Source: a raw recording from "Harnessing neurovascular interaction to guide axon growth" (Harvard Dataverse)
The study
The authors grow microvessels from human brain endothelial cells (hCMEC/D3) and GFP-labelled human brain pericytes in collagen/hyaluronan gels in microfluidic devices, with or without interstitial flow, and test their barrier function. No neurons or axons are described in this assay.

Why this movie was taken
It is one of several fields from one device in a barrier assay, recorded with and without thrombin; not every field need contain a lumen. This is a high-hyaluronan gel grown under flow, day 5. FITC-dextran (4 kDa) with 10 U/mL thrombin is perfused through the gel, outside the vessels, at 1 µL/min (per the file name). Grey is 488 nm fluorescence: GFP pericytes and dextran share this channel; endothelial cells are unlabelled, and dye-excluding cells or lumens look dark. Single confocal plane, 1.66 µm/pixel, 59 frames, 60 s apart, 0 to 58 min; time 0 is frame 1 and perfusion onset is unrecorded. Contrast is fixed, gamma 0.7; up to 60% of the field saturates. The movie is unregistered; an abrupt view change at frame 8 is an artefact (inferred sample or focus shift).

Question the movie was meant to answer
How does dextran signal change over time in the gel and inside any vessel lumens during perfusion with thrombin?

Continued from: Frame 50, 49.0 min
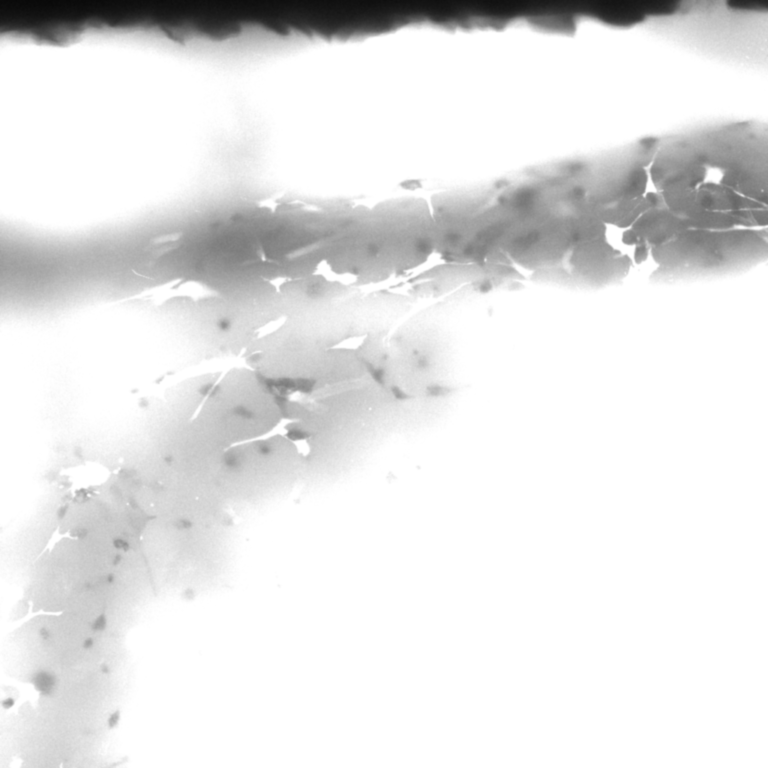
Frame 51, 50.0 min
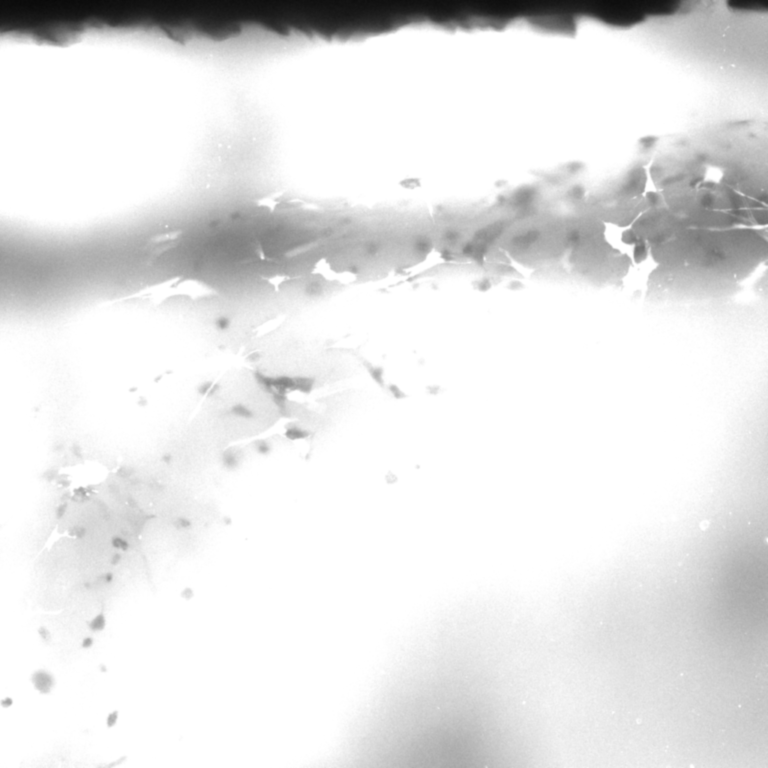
The second dextran pulse is moving inward while its outer source already weakens, repeating the pattern of the first pulse at 7 to 8 minutes. Within one minute the far open side drops out of saturation, with two especially dim pockets, while gel among the deeper pericytes brightens and much of it saturates. These opposite changes fit flow carrying tracer into the matrix as more dilute fluid follows outside, although changing out-of-focus glare may contribute. The dim strip beneath the upper border persists, so delivery remains uneven.

Much of the long pericyte chain and several cells at the band's far end merge into equally bright dextran, whereas a pericyte at the opposite end reappears as its surroundings dim; neither shows retraction or outgrowth.

Many compact dye-excluding cells remain dark even inside saturated gel, which argues against rapid, wholesale dye entry. Some look paler, but glare from other planes could cause that. No lumen is resolved, so thrombin's effect on the barrier remains untested.

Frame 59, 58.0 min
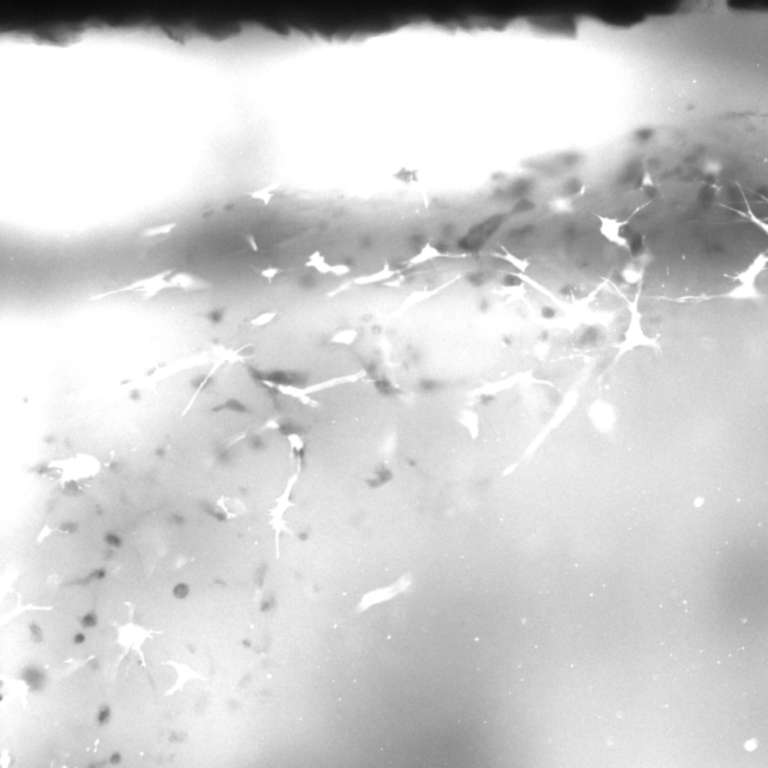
The second dextran pulse partly fades from the open side and the deeper gel. Most of the loss comes by 53 minutes and slows afterwards, while the border pools stay saturated. Both regions remain brighter than before the pulse, by roughly a quarter to a third, so the pulse has left tracer behind rather than washing out. A fall over hundreds of micrometres within about three minutes is too fast for diffusion alone, so weaker supply and flow probably dilute the tracer; loss of glare from fluid above or below the plane may contribute.

As the dextran thins and the gel slides further back, the long pericyte chain and several branched stars reappear with extended processes. The many-spiked star that had become a round spot shows its spikes again, so it had left the plane rather than rounded up. None of these cells shows obvious thrombin-driven contraction.

The compact dye-excluding cells remain dark, so the pulse did not visibly fill them. An elongated body under the upper border sharpens again, about 80 µm long and joined by a thin neck to another dark body, perhaps a short endothelial cord. It still has about 0.6 of the surrounding signal, close to its value at 10 minutes, so it shows no selective filling, but no walled lumen is resolved. This field therefore records uneven, pulsed delivery of dextran to the gel and leaves thrombin's effect on the vessel barrier untested.

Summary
This is an engineered brain microvascular tissue of unlabelled endothelial cells and GFP pericytes in a hyaluronan-rich gel. Dextran and thrombin arrive from outside the vessels, so a leak would carry dye inward into a lumen. At 0 min nearly all signal is pericyte GFP. Haze reaches both sides of the tissue from 2 min, and bulk dextran bathes the gel by 7–8 min. The open side then loses tracer until about 17 min and recovers from about 18 to 48 min, while the border pools saturate. A small, brief pulse crosses the deeper gel at 32 min, and a second bulk pulse arrives at 49 min and partly fades by 53 min. Overlapping fields of the same device change in the same minutes. Changes this fast and uneven imply flow-driven supply as well as diffusion, although out-of-plane glare may contribute. Compact dye-excluding cells, probably endothelial, stay dark throughout. From about 7 min the gel slides tens of micrometres past the fixed device wall, stops near 27–30 min and slides back, so pericytes leave and re-enter the focal plane. By 58 min several seen earlier are back with similar long processes, so they show no gross thrombin-driven retraction.

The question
The movie answers it partly for the gel and not at all for lumens. Gel dextran rises from near black (0 min) to widespread signal (8 min), then changes unevenly: the open side is depleted (17 min), recovers from about 18 min, nears a plateau (48 min), surges at 49–50 min, and at 58 min remains brighter than before the pulse across much of the gel. Saturation, pericyte GFP and movement through the focal plane prevent reliable concentrations or permeability estimates. No walled lumen is resolved in any frame. The dark bodies could be solid cells or cords. The largest, under the upper border, keeps about 0.6 of the surrounding signal at 10 and 58 min, which shows no selective filling, but neither leak nor an intact barrier is shown. Without the matched no-thrombin recording, no change can be assigned to thrombin.

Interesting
First, pericytes keep their shape during perfusion. The branched cell and long spindle near the open side look similar at 8 and 58 min, a many-spiked star that seemed to round up regains its spikes, and an overlapping field in another plane shows the spindle and spiky cell extended at 48 min. Rat brain pericytes respond to thrombin with cytokine expression and by loosening nearby endothelial junctions (PMC5425209), so a response need not be contraction; these cells may also receive too little. I am fairly sure that gross retraction is absent, but small contractions could be missed. Registered z-stacks with labelled thrombin and a contractility reporter would test this.

Second, a dim strip persists beneath the upper border through both bulk pulses. It runs roughly parallel to the device wall and holds its position while cells slide through it, so the device's shape or uneven out-of-focus light explains it better than dense cells, though diverted flow remains possible. Photobleaching recovery, bead tracking and an image of the empty device filled with dextran would separate these.

Third, the gel moves out and back after the first bulk pulse. Pressure or swelling could do this; a static-culture movie without thrombin also slides and reverses, so thrombin is not required. Pressure recording with beads fixed in the gel would test it. Many compact cells also still exclude dye after the pulses, which suggests intact membranes, though their endothelial identity is only probable. CD31 staining, a viability dye and a separate-colour dextran would test identity, survival and hidden lumens.

